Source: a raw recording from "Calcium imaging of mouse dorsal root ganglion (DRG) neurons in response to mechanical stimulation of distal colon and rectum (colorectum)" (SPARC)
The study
The authors image whole DRGs, ex vivo and still connected to the colorectum, to characterise how colorectal sensory neurons respond to mechanical and chemical stimuli and where they lie across thoracolumbar and lumbosacral ganglia.

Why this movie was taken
It is one of many recordings, here the L2 ganglion of mouse 20200625 (female, 25.1 weeks, saline group). The stimulus, read from the file name, is probably graded colorectal distension (15 to 60 mmHg steps); onset times are not recorded. VGLUT2 sensory neurons express GCaMP6f (brighter when calcium rises); only a small share of a ganglion's neurons serve the colon. Top: widefield fluorescence, reduced in size. Bottom: same field, aligned, showing each spot's rise over baseline relative to its surroundings (black none, white 4%), lightly smoothed in space and time. It hides field-wide changes; focus shifts, movement or debris can light it up, and rings or crescents during shifts are probably dust. One frame in 12 of 2100 was kept (175), so brief events can be missed. No time stamps or scale; complete recordings in this series last about 30 to 35 s. Nobody selected it for its content, so it may be uneventful.

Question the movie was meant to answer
Do any neurons in this ganglion change their calcium signal during the recording, and if so, which, when and for how long?

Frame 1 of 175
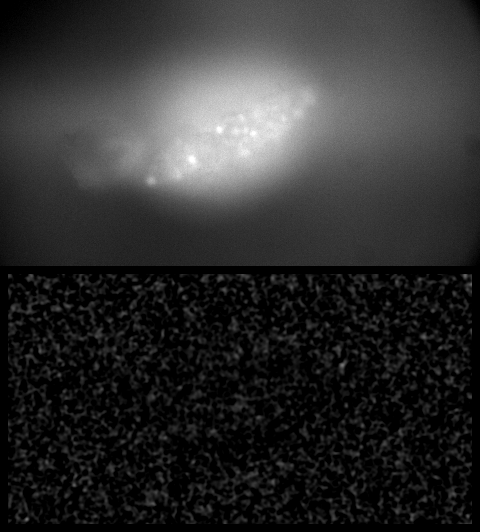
This L2 ganglion holds the cell bodies of sensory neurons whose axons run one way to peripheral targets and the other to the spinal cord. A small share of them innervate the colorectum. When distension stretches the gut wall, mechanically gated channels in those endings depolarise them. Spikes then travel along the axon and can invade the soma, where voltage-gated channels admit calcium. GCaMP6f in the VGLUT2 neurons, which are mostly glutamatergic afferents including many nociceptors, reports that entry as a rise over tens to hundreds of milliseconds and a slower decay. Graded pressure, if that is the stimulus here, would test which neurons respond and at what threshold.

At this moment the neurons appear to be at rest. A handful of somata stand out along the ganglion's long axis, within a diffuse glow from cells above and below focus. Their steady brightness probably reflects high GCaMP6f expression, resting calcium or shallow position, and does not by itself show firing. None of them rises above baseline in the change map, which carries only noise-like mottling. One faint speck lies just beyond the ganglion's far tip, outside the resolved somata, so I would not call it a neuron.

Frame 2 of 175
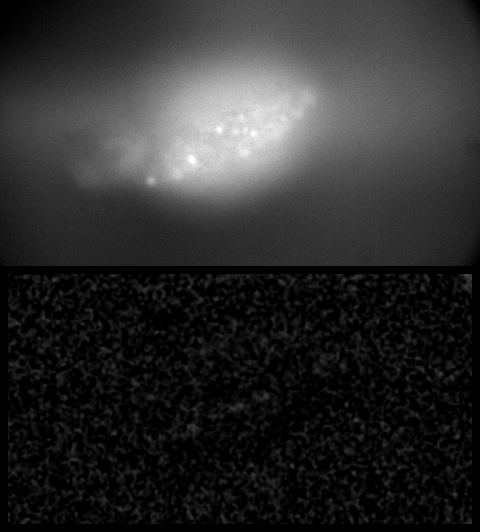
The ganglion's neurons still appear to be at rest, with no soma showing a calcium rise that clearly exceeds the flicker. The same somata stand out at about the same brightness. If this recording lasts the usual 30 to 35 s, only about 0.2 s has passed. A GCaMP6f transient could begin within that time, but one frame could not establish that it is sustained.

Very weak patches in the change map now lie near the brighter mid-ganglion somata and the bright soma toward the ganglion's near end. They barely exceed the mottling, and a slight focus change would affect the brightest cells most, so I would not call them firing; a real response should grow or persist in the same cell. The speck beyond the far tip has faded, which supports leaving it out as a neuron. Either distension has not begun or it has not detectably recruited these cells.

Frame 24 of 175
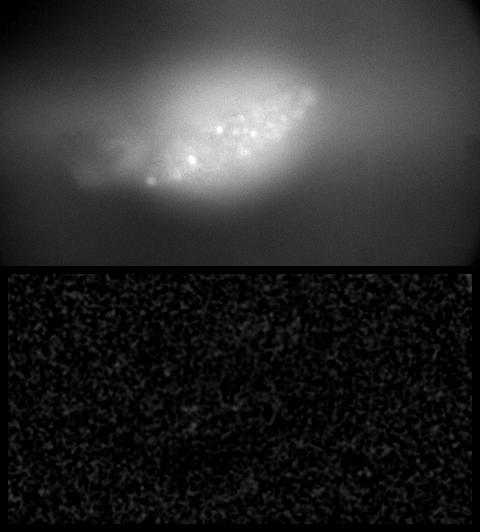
The ganglion's bright neurons remain quiet through roughly the first 4 to 5 s, assuming the usual recording length: no near-end or mid-ganglion soma shows a calcium rise that builds or holds. The weak patches over these cells come and go without growing. A spike train would load a soma with calcium faster than it could be cleared, so GCaMP6f should climb and then decay. The flicker instead fits tiny shifts of bright cells, as suspected earlier.

One dimmer neuron along the ganglion's margin, short of its far tip, may have taken up calcium briefly. A soma-sized patch appears over a soft-edged cell body at frame 16, is strongest at 18 to 19 and is gone by about 22, roughly a second in all. Its peak, about 1 to 1.5% over baseline, is small, as expected for a deep cell diluted by the surrounding glow. A short burst could produce this rise and decay. However, a dark thread beside the cell, probably debris, shifts at the same moment, and two faint dust-like marks strengthen with it, so I count the cell as a candidate only. Distension may not have started, or the few colonic afferents here may be below threshold or out of focus.

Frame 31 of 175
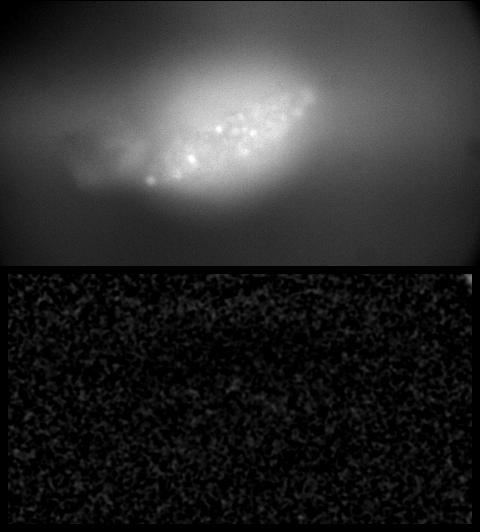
The ganglion's neurons are still quiet at roughly 5 to 6 s, assuming the usual recording length. The bright near-end soma and the mid-ganglion somata keep about the same GCaMP6f brightness, and the weak patches close to them shift and fade instead of building. Sustained firing should have left calcium accumulating in the same soma across several of these frames, so nothing here indicates an afferent being recruited. A few isolated spikes could still fall below this detection limit.

By frame 31 the ganglion has probably moved very slightly: the aligned field has a thin new border, and the glow at its far corner is an edge effect, well away from any neuron. The stretching gut could tug the ganglion through its attached nerve, but bath flow or drift would do the same, so this does not date the start of distension. If the gut is already being stretched, the visible neurons either do not serve it or remain below threshold.

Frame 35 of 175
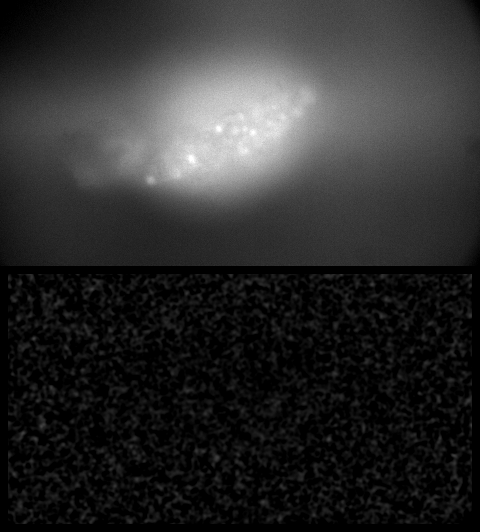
The neurons show no convincing calcium response through about 6 to 7 s, assuming the usual recording length; what changed was the ganglion's position. It jumps by roughly a third of a soma's width at frames 31 to 32. Two faint arcs strengthen together at frame 32 and fade by frame 35, in step with the edge effect. They curve the same way and do not fill any resolved soma, so dust displaced by image alignment explains them better than two afferents firing together. A calcium rise should fill a cell body and decay on that cell's own timing. The faint mid-ganglion patch at frame 31 was probably the start of one of these arcs.

The ganglion recoils within about half a second, but only partway: by frames 34 to 35 it rests a little away from where it began. A pull from the attached gut that is partly kept up could do this, as could bath flow or drift, and none of these dates distension. Spontaneous gut contraction may be less likely, because a closely related preparation keeps nifedipine, a calcium-channel blocker that relaxes gut muscle, in its bath (PMC6513768). The bright near-end and mid-ganglion somata are unchanged afterward, so the movement was not followed by detectable recruitment of these cells.

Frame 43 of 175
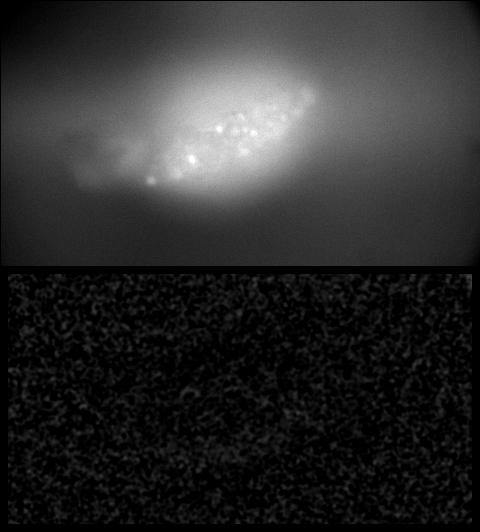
The ganglion's neurons still show no recruitment at roughly 7 to 8 s, assuming the usual recording length. The tissue has not gone back to its starting position since the jump at frame 32; it stays slightly displaced and shifts a little further by frame 43, when the thin alignment border and a faint arc beside the mid-ganglion somata are seen. The arc, just emerging at frame 42, fills no resolved cell body, so it again fits displaced dust better than calcium entry. A weak haze along one flank of the ganglion comes and goes from frame 38; it has no soma-sized outline, and a slight tilt or focus change could produce it.

This second shift is much smaller than the first and sits on top of a held offset, so it looks more like slow settling or a gentle sustained pull on the nerve than a repeat of the first tug. The bright near-end and mid-ganglion somata keep their GCaMP6f brightness, so any pull has not detectably made these cells fire.

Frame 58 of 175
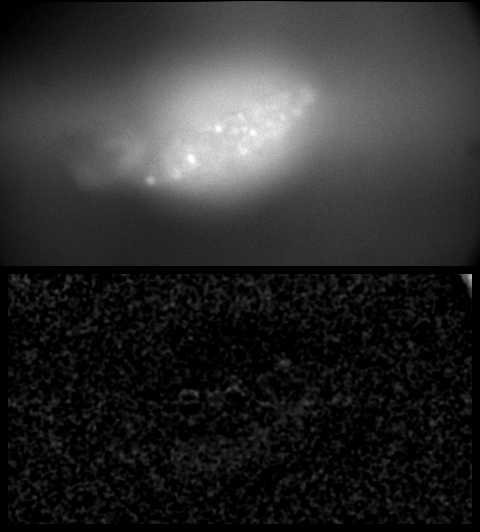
One dim neuron along the ganglion's margin, short of the far tip, may again be taking up calcium, at roughly 10 to 11.5 s if the recording has the usual length. A soma-sized patch rises over its soft-edged cell body from frame 56 and is clear at 57 to 58. It lies over the same cell that brightened around frames 16 to 21. This time the tissue is slightly less displaced at 56 and 57 than just before, so a growing displacement did not set it off. The nearby dark thread shifts too, so I would still call it a candidate rather than an established response.

The ganglion meanwhile stays displaced and creeps a little further. The paired arcs are faint at frames 45 and 48, then clearer from 51 through 58, and the far-corner edge glow comes and goes. Both arcs keep the same curvature and neither fills a soma, so they still fit dust displaced by alignment. A slow pull from a gut held under pressure could cause this, as could drift. The haze along the opposite flank also continues without soma outlines, as tilt or defocus would produce. The bright near-end and mid-ganglion somata show no clear rise.

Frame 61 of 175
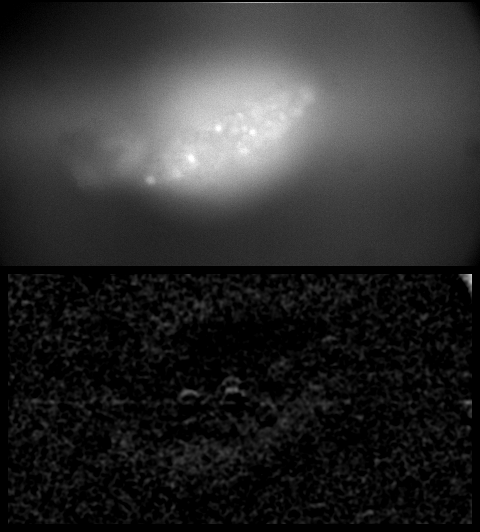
The ganglion is being displaced further, at roughly 10 to 12 s if the recording has the usual length, and its bright neurons still show no detectable firing. Both arcs sharpen steadily from frame 58 to 61, and a faint straight line now crosses the field at their level, running well beyond the ganglion. No cell or axon would follow that path, so it is probably a fixed camera pattern displaced by alignment, which strengthens the same reading of the arcs.

The haze along the lower flank strengthens while the opposite flank darkens. This paired change suggests tissue shifting or tilting relative to the light and focus rather than many neurons taking up calcium together. The candidate cell near the margin fades by frame 60 just as the displacement grows, which is the opposite of what a mark made by the movement should do and would suit calcium being cleared after a short burst. It brightens faintly again at 61, when movement makes it hard to judge. The bright near-end and mid-ganglion somata show no rise filling their cell bodies. Continued gut stretch could pull on the nerve, but slow drift remains equally possible.

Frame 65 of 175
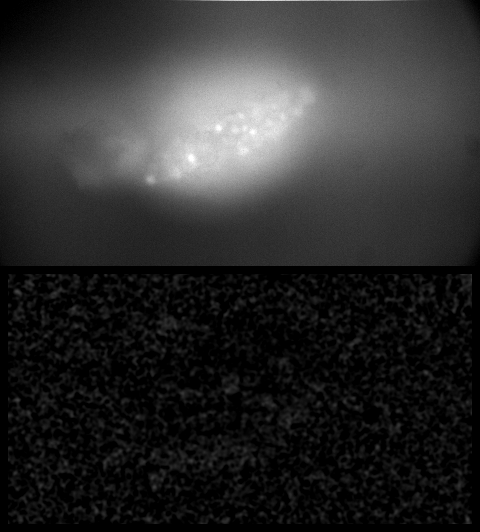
The ganglion has probably relaxed back toward its starting position at roughly 11 to 13 s (if the recording has the usual length), and its bright neurons are not convincingly recruited. The displacement peaks around frames 62 to 63, then falls within about half a second: by frame 65 the arcs, the straight line and the far-corner glow have almost vanished together, and the flank haze has faded to a trace. The sustained displacement of the previous several seconds has therefore ended. The release could follow a gut contraction or a change in pressure, but drift or bath flow remains possible.

The candidate neuron near the margin, short of the far tip, brightens a second time at frames 62 to 63 and then fades. GCaMP6f could decay that fast after a short burst. This second rise coincides with the movement peak, so it is weak evidence on its own; the rise at 57 to 58, before the large displacement, is the better one. The bright near-end and mid-ganglion somata show no calcium rise outlasting the shift.

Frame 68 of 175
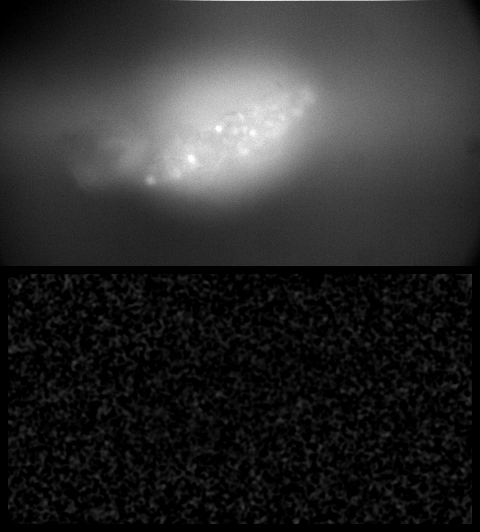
The ganglion has settled, and its neurons are at rest, at roughly 12 to 13.5 s if the recording has the usual length. The last traces of flank haze and the weak patch beside the bright mid-ganglion somata fade by frames 66 to 67. By frame 68 only noise-like flicker remains, with no soma standing out. The tissue stops slightly short of where it began the recording, so part of the earlier shift has been kept.

Sustained afferent firing, or calcium clearing slowly after a strong burst, should have left at least one cell body elevated once the movement ended. None is, so any discharge hidden by the displacement was brief. That includes the candidate cell near the margin, which has dropped back almost to baseline within about a second of its last brightening. If the pull came from the gut, it did not leave the visible neurons detectably active. They may serve other targets or remain below threshold, or distension may not yet have begun.

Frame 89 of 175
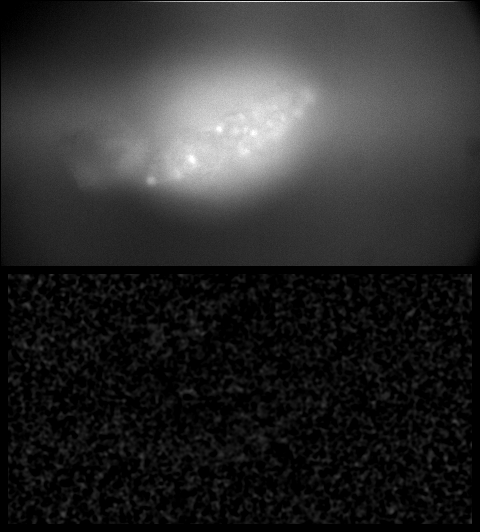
The ganglion's neurons stay at rest through roughly 15 to 18 s, assuming the usual recording length. From frame 68 to 85 the tissue is also still, and no soma rises above the flicker. These 3 to 3.5 s are the cleanest test since the large displacement: with little movement to mask a response, ongoing afferent discharge should have shown as calcium building in at least one resolved cell body. Sparse spiking, or firing in neurons deep in the diffuse glow, could still be missed.

By frame 89 the ganglion has probably begun to shift again. The alignment border returns, with a faint arc near the mid-ganglion and weak haze along the lower flank, much as in earlier shifts. Neither fills a soma, so I would not read them as calcium entry. The pause makes the movements look irregular, more like intermittent gut contraction or drift than steady perfusion pulses, though the evidence is thin.

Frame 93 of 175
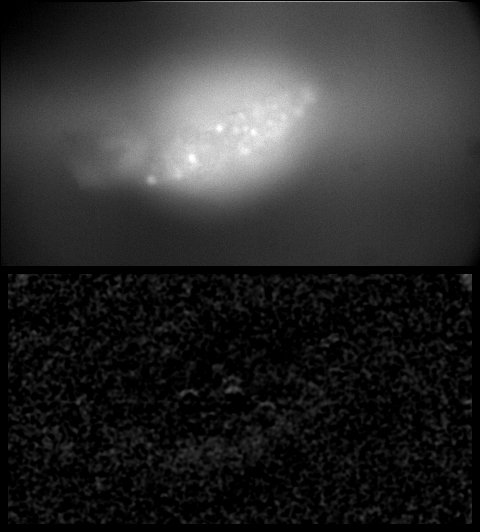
The ganglion is probably being displaced again, without detectable firing in its neurons, at roughly 16 to 18.5 s if the recording has the usual length. The movement builds over about 0.7 to 0.8 s: the two arcs strengthen from frame 90, the far-corner glow returns by 91, and the lower-flank haze thickens through 93. A third faint arc emerges among the far-half neurons by frames 92 to 93. Although it lies close to resolved somata, it curves like the others and fills no cell body, so I read it as another displaced dust edge rather than calcium entry.

The haze again spreads along the flank without soma outlines, as tilt or defocus would produce. The bright near-end and mid-ganglion somata show no rise of their own. This recurrence fits intermittent pulling by the attached gut, but drift or bath flow could do the same, and displacement could hide a weak response until the tissue settles.

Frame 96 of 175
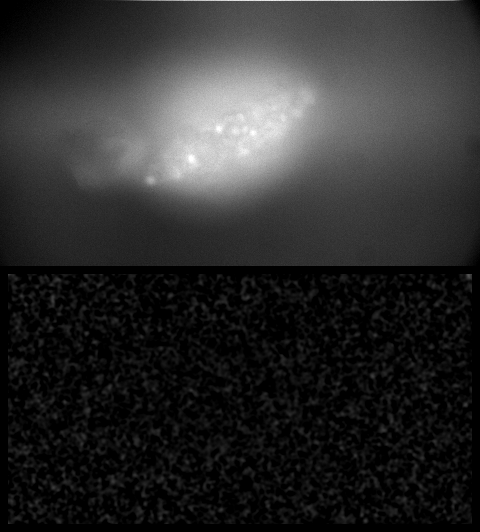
The ganglion has probably slipped back toward its resting position, leaving its neurons with no detectable calcium rise at roughly 16 to 19 s if the recording has the usual length. The displacement keeps growing through frame 95 and is then lost within a single kept frame, about 0.2 s: by 96 both arcs, the lower-flank haze and the third arc among the far-half neurons have all vanished. That shared timing supports reading the third arc as displaced dust, since calcium in a cell that had fired would decay on its own schedule.

With the tissue released, no bright near-end or mid-ganglion soma stays elevated, so a strong burst hidden by the movement is unlikely, though a brief, weak one could already have decayed. As in the larger shift, the displacement built more slowly than it released. Tension from the attached gut letting go could do this, but so could tissue catching and slipping in the bath.

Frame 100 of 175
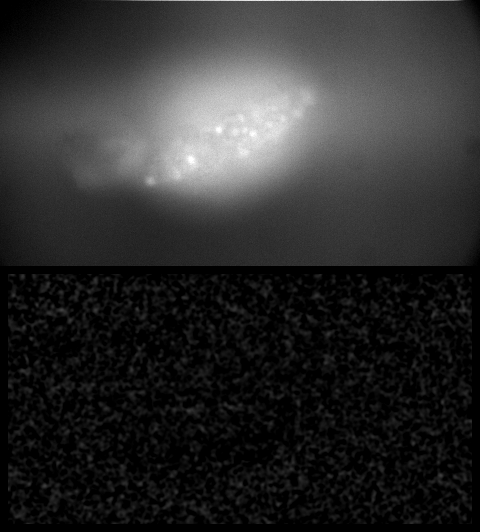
The ganglion's neurons stay at rest at roughly 17 to 20 s if the recording has the usual length, while the tissue carries on past its mid-recording resting place and comes to lie close to where it began. No resolved soma shows a clear rise in the four frames after the displacement, so this short pause of about 0.7 s shows no delayed or lingering calcium load from firing that the movement could have hidden.

A very faint, short streak appears among the mid-ganglion somata around frames 98 to 99 and is almost lost by 100. It barely exceeds the mottling and fills no cell body. It lies on the opposite side of the dust marks from the earlier arcs, as expected once the tissue has moved the other way, so it does not indicate spiking. The bright near-end soma also keeps its GCaMP6f brightness. More than halfway through, the bright neurons give no sign of recruitment, although isolated spikes or cells deep in the diffuse glow could escape detection.

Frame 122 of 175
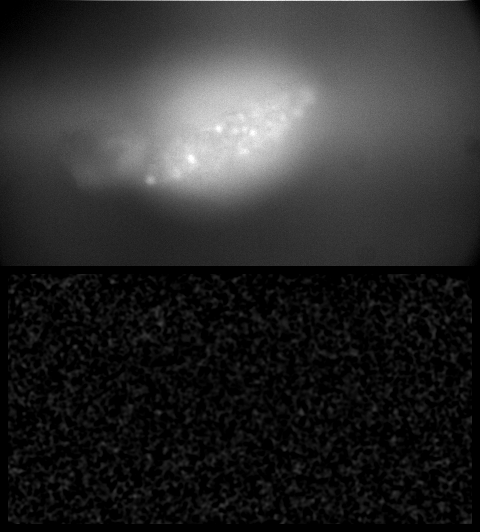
One dim neuron may fire again during a still period, the cleanest sign so far, at roughly 18 to 21.5 s if the recording has the usual length. The soft-edged cell body near the ganglion's margin, short of the far tip, brightens at frames 104 to 108, most at 106, and again faintly at 113 to 114. The tissue holds its position across these frames, and the dark thread beside the cell hardly moves at 105 to 107, so displacement explains this rise poorly. Its small size, about 1%, and its second or less of duration fit a short burst in a cell diluted by out-of-focus glow, but it remains close to the detection limit.

No near-end, mid-ganglion or other far-half cell body rises and holds through frame 122, although sustained discharge should have loaded a soma with calcium across several frames. The faint mid-ganglion streaks around 107 and at 115 to 118 are thin, change together and fill no soma, so they are probably weak dust edges. By 121 to 122 the tissue starts to shift again and the streaks disappear. If the gut is being distended, it is not detectably recruiting the bright neurons.

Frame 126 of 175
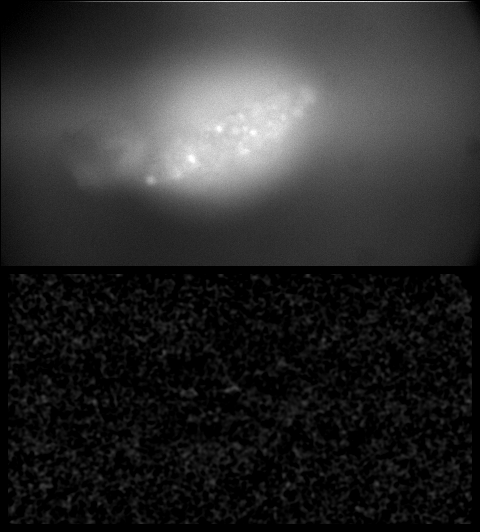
The ganglion has begun to shift again after its quiet stretch, with no sign that its bright neurons are firing, at roughly 21 to 25 s if the recording has the usual length. The movement builds gradually from about frame 121 and becomes obvious at 125, when the alignment border and the two mid-ganglion arcs return together; they hold through 126 with a trace of far-corner glow and lower-flank haze. Two afferents recruited by distension could start firing together, but these marks sit where the earlier arcs did and fill no cell body, so displaced dust remains the better reading.

The bright near-end and mid-ganglion somata keep their GCaMP6f brightness. This onset comes about 5.5 to 6.5 s after the one at frame 89, whereas the jump at frame 31 and the start of the largest displacement near 59 were about 5 to 5.5 s apart. In related work the distension steps lasted 5 s each (PMC6513768), so pressure steps pulling on the nerve are one possible cause, but without a pressure record this is a guess and slow drift remains possible.

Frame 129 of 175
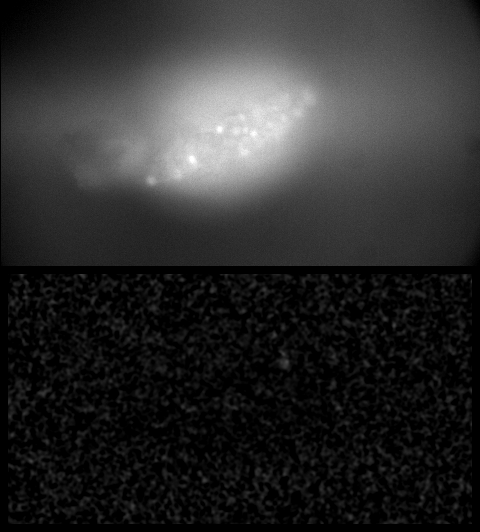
One neuron toward the far end of the ganglion is probably taking up calcium, at roughly 21.5 to 26 s if the recording has the usual length. A soma-sized patch near the margin, short of the far tip, is faint at frame 126, stays in place through 128 and is clearest at 129. It lies over the same soft-edged cell body that brightened briefly around frames 18, 57 and 106. Meanwhile the two mid-ganglion arcs fade at 128 and are gone by 129 with the border along one edge, so the ganglion is moving back rapidly.

The rise strengthens steadily while the displacement collapses, as calcium loading in a firing soma would and a mark tied to the movement would not. It is small, near 1.5% over baseline, which a deep cell under diffuse glow could give even when firing clearly. The dark thread beside it shifts at the same time, so local movement is not fully excluded, and the rise needs to persist while the tissue is still. The bright near-end and mid-ganglion somata remain at rest.

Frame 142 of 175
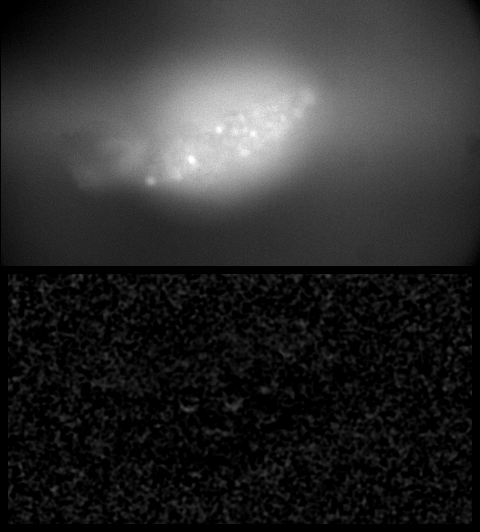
One neuron toward the far end of the ganglion probably fired a short burst and then recovered, the longest and strongest of several rises in the same cell. The patch over its soft-edged cell body strengthens to a peak near frame 132, about 2% over baseline, is still clear at 135 and is gone by 138. Counting from its first trace at 126, it lasts about 2 to 2.4 s, ending near 23 to 27.5 s if the recording has the usual length. That fits calcium entering during a run of spikes and then being cleared, rather than sustained discharge to held pressure.

The rise does not follow displacement: it continues as the tissue crosses from one side to the other, outlasts the shift of the neighbouring dark thread at 134 to 136, and ends while the tissue position is unchanged. Its small size and the thread's movement at the peak still keep it short of certain.

The mid-ganglion arcs seen from 130 onward curve the other way from those at 125 to 126. The ganglion has therefore not been pulled again; it has returned close to its starting position and stays there. The bright near-end and mid-ganglion somata show no rise of their own.

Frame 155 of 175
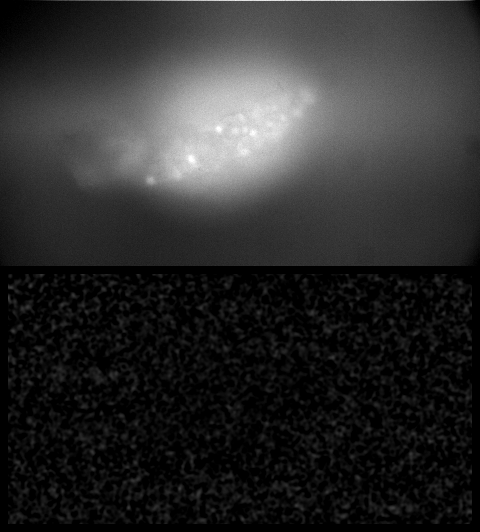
The bright neurons are at rest as the ganglion leaves the position it had held since about frame 130, at roughly 26 to 31 s if the recording has the usual length. That position was close to where the recording began. The mid-ganglion arcs persist from frame 142 through 149, weaken around 151, linger at 153 and are gone by 155, when the alignment border lies along a different edge, so the tissue has begun to move off again. Slow gut tone or changing pressure could do this, but so could drift.

The candidate cell near the margin is quiet through frame 149, showing that this tissue position does not by itself light it up. It brightens faintly at 151 to 152, too weakly and too briefly to count as another burst. A paired bright and dark band at frame 149 lies beyond the upper margin, spans many cell widths, moves on at 150 and is gone by 151; passing debris fits better than any neuron. With the arcs gone, no near-end, mid-ganglion or far-half soma stays elevated, which argues against strong firing hidden by the movement, though not against a few spikes.

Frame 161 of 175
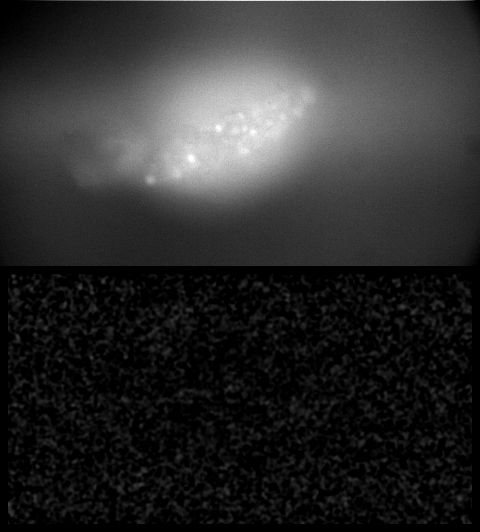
The ganglion's neurons remain at rest for about another second, to roughly 27 to 32 s if the recording has the usual length. No near-end, mid-ganglion or far-half soma rises and holds, and the candidate cell near the margin stays quiet, so no delayed calcium load follows the long hold.

The tissue drifts slowly from frame 155 to 161, moving again in the same direction as the earlier displacements but by a small amount. At 161 a very faint streak appears beside the mid-ganglion somata, with a trace of haze along the upper flank. Neither fills a cell body and both barely exceed the flicker, so this small shift explains them better than calcium entry. A slow return of tension on the nerve could move the tissue this way, as could drift. Isolated spikes or deep cells could still be missed.

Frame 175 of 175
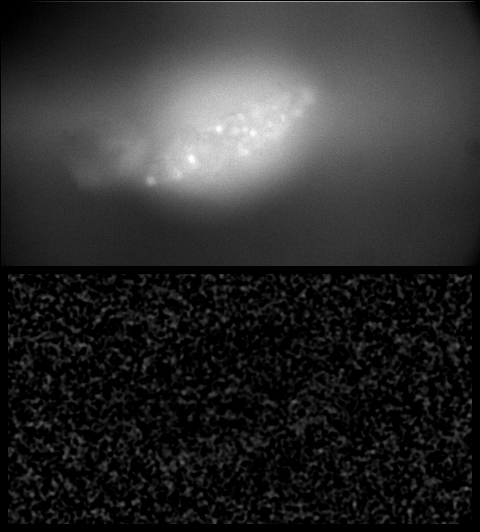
The ganglion's neurons end the recording at rest, with no calcium rise through its final 2.5 to 3 s. The tissue stays slightly displaced: weak streaks reappear beside the mid-ganglion somata from frame 163 to 173, and faint haze returns along the lower flank by 168. A faint curved mark near the far tip at frames 173 to 174 is the rim of another dust disc, not a neuron. The stronger mottling at 175 extends well beyond the ganglion, so it is noise, perhaps from less smoothing at the end, and not neurons activating together.

Overall, the bright, sharply resolved somata show no convincing calcium rise. One dim, soft-edged neuron near the margin, short of the far tip, brightened repeatedly: around frames 16 to 21, 56 to 59, 104 to 108 and, most strongly, 126 to 137. It is probably a neuron firing short bursts, spontaneously or in response to the gut, but the rises are only 1 to 2% and a neighbouring thread shifted during three of them. If the colorectum was distended, most visible neurons serve other targets or stayed below threshold. Sparse spikes, deep cells and brief events could have been missed, and the repeated movements do not prove gut contraction.

